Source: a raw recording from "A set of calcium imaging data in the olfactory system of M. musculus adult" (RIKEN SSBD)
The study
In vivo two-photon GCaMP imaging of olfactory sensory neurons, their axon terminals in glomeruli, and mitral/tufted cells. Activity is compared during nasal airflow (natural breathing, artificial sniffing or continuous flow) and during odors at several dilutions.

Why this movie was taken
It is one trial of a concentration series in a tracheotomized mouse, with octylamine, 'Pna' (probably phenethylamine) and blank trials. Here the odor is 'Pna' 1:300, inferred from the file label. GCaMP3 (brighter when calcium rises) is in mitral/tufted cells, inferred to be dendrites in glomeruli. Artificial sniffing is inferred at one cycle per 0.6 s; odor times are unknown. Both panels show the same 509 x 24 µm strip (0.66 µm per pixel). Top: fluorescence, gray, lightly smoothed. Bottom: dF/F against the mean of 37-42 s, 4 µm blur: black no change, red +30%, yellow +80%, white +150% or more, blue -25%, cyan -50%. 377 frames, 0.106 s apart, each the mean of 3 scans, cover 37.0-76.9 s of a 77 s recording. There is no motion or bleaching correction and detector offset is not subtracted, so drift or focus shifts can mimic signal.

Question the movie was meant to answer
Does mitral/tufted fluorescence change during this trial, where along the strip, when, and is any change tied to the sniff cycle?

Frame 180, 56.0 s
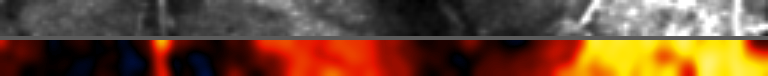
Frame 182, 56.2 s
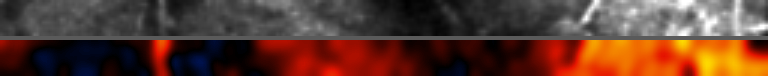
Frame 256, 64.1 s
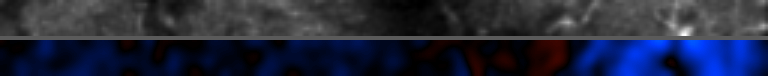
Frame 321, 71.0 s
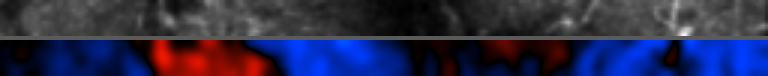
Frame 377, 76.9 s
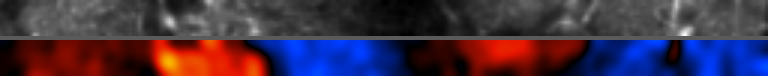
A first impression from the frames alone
The sniff-stop map is close to the inverse of the odor map, territory by territory. Seen: the middle and bright end, which were the main odor-excited and sniff-following neuropil, fall about 15-20% below baseline after the rhythm stops. The territories that odor left near baseline or recruited only weakly (past the thin process, dim neuropil, far end) rise instead. The same oblique border that edged the middle's odor response at 55-61 s separates the riser from the faller after 71 s, so one probable glomerular boundary is crossed by opposite signs in two conditions. Inference: airflow-driven glomeruli may hold weakly driven neighbours down through short-axon and periglomerular cells, so losing the drive releases the neighbours. Selective activation by a new airflow state is the rival. The blank trial shows the same pattern more weakly, so odor is not required.

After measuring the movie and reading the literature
Stopping sniffs dims some glomeruli, brightens others
When the artificial sniffing rhythm stops, one patch of smell-processing tissue in a mouse's olfactory bulb dims and the same other patches brighten in five of five trials of one strip, but this is not a mirror image of the odor map, and why the patches brighten is untested.

The cause cannot be tested here: there is no airflow log, sensory-axon imaging, receptor block or z-stack, and all five trials are one strip in one mouse.

What is seen is solid. Mitral/tufted neuropil follows a 1.67 Hz artificial sniff until about 70 s, when the rhythm stops. The middle territory, with the strongest rhythm, then drops by 39 points of baseline on the gray panel (less on the color panel), while past-process rises 56, dim 41 and far left 21. Equally spaced windows during sniffing never give such changes. The oblique edge between riser and faller nearly coincides with the edge of the middle's odor response, consistent with a glomerular border. The middle falls and these territories rise in five of five trials, blank included. The bright end falls clearly in only two of five, and in this movie it had fallen before the stop.

The title is too broad. Stop maps agree across trials (r 0.72-0.94) while odor maps vary. The negative stop-odor correlation in four of four odor trials depends mainly on two territories; without them it is near zero in all three Pna trials, though still -0.43 with octylamine. The thin process and dim neuropil are excited by odor here and also rise after the stop. Deep sniff modulation goes with falling in five of five trials, as the first reader predicted, yet past-process follows sniffs and rises.

Release by a silenced neighbor is weakened. With octylamine, past-process climbs 90% while the middle keeps following sniffs. In one Pna 1:2700 episode middle and bright end are both low without any riser rising, though it lasts only 1.4 s. In three of three Pna trials the bright end stays low for 6.5 s while dim stays flat. In its favor, larger middle loss goes with larger gain (r=-0.72, n=5, not significant), and Pna 1:100 shows a slow rise as the middle declines.

The best reading is a flow-state change with territory-specific sign: prompt loss of airflow drive in some neuropil and a rise 0.5-4 s later in others. Airflow-linked inhibition of wider or within-glomerulus origin, and excitation by the new nasal state or residual odorant, both fit; blank gives the smallest past-process gain but was also the earliest trial opened. A focus shift is unlikely but not excluded, since the middle's texture changes beyond noise (0.80-0.89).

The nearest opened paper, PMC3027679, shows airflow-sensitive rat mitral/tufted cells mostly silent without flow; PMC6597857 shows clean-air inhalation suppressing some mouse cells. What is left as new is the repeatable mixed-sign map at the sniff stop, unless the source paper, which could not be read, already shows it.

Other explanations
1) Neighbor-specific release (first reader), about 12%. For: shared border in this and most trials; fall precedes rise in 5 of 5 by half-time; larger middle loss goes with larger past-process gain (r=-0.72, n=5, not significant); in Pna100 the slow pre-stop rise of past-process (+2 to +13%) accompanies a decline of the middle mean (+27 to +10%); in Oca900 dim is up 23% while the bright end is down 21%, though odor is a confound there (all). Against: in Oca900 past-process climbs 0 to +90% at 58-69.9 s while the middle keeps a 25-30 point rhythm and, after falling to -3%, returns to +7%; in 1 of 1 episode with middle and bright end both depressed during sniffing (Pna2700, 62.2-63.6 s, -22% and -26%) past-process (-3%) and dim (-1%) do not rise; in 3 of 3 Pna trials the bright end stays 16-29% low for 6.5 s while dim stays at -3 to +3%. Limits: the Pna2700 episode lasts 1.4 s, near the rise time, and is shallower than the post-stop -36%. Weakened, not excluded.
2) Excitation by the new flow state or residual odorant in a still nose, about 30%. For: past-process gain is smallest in blank and larger in 4 of 4 odor trials; slow rise; late octylamine rise of the same territory. Against: present in blank; blank was also the earliest trial opened, so odor and history are confounded.
3) Brain state, CO2 or anesthesia, about 8%. For: slow onsets. Against: tied to the stop in 5 of 5; riser fluctuations not consistently shared.
4) Axial shift or display effect, about 5%. Against: lateral shift 0-0.05 pixel at the stop; staggered times; opposite signs; edge shared with odor response. Counter-evidence: texture does change beyond noise. Noise-corrected pre/post correlation is 0.80-0.89 in middle, 0.91-0.99 in past-process, 0.96-0.98 in dim; changes in which dendrites are active would do this too, but so could a small z shift. No z-stack.
5) Arithmetic coupling: a sniff-excited territory must lose mean signal when sniffs end, so stop~sniff anticorrelation in fallers needs no interaction (inference).

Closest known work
Nearest: PMC3027679 (opened, passages): rat, tracheal double cannulation, deodorized nasal airflow ON versus OFF. 12 of 45 mitral/tufted cells were airflow-sensitive; with airflow off 75% of these were silent. Same: airflow loss lowers a subset. Differs: single units, no map; passages read report no group rising on airflow loss.
PMC6597857 (opened, passages): anesthetized mouse, artificial inhalation, calcium imaging; clean-air inhalation phasically suppressed 21 of 231 superficial tufted and 2 of 89 mitral cells. Same: inhalation can suppress output cells without odor, so some rise on stopping would be expected. Differs: no sniff-stop test in passages read.
PMC13116878 (opened, passages): awake mouse glomerular basal map; nostril plugging lowers it at group level over 40-80 min; cites Iwata 2017 for airflow-responsive mitral dendrites in about 80% of glomeruli versus about 50% for axons. Differs: minutes, not seconds.
PMC11908152 (opened, passages): more excitation goes with more suppression in other mitral/tufted glomeruli during odor. Differs: odor, awake.
PMC7378796 (opened, passages): sniff locking without odor.
PMC6367436 (abstract only): strong lateral inhibition scarce, from a handful of unorganized surrounding glomeruli.
Left as new, if the source does not show it: a repeatable mixed-sign map within seconds of the sniff stop, with risers beside a faller.

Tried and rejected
Whole-map inverse of the odor map: not supported beyond middle and bright end in 3 of 4 odor trials (Oca900 still gives -0.43). Sign set by sniff depth: rejected on past-process and far left. Sniff antiphase between middle and past-process: not found; within 11-25 degrees in 5 of 5, by a measurement that does detect the bright end's 81-108 degree offset; apparent antiphase in a check came from unequal fit frequencies. Shared or opposed post-stop fluctuations: inconsistent. Slow drift or bleaching: sniffing-period windows give only small falls, never rises like these. Duplicated frames, saturation, lateral motion: none that matters. Averaging: each frame is 3 scans and my profiles average 12 rows, but both row halves agree in sign, and averaging cannot create opposite slow changes; it can blur onset times by about 0.1 s, plus 0.6 s smoothing in the half-times. One planned search on odor after-responses could not be run.

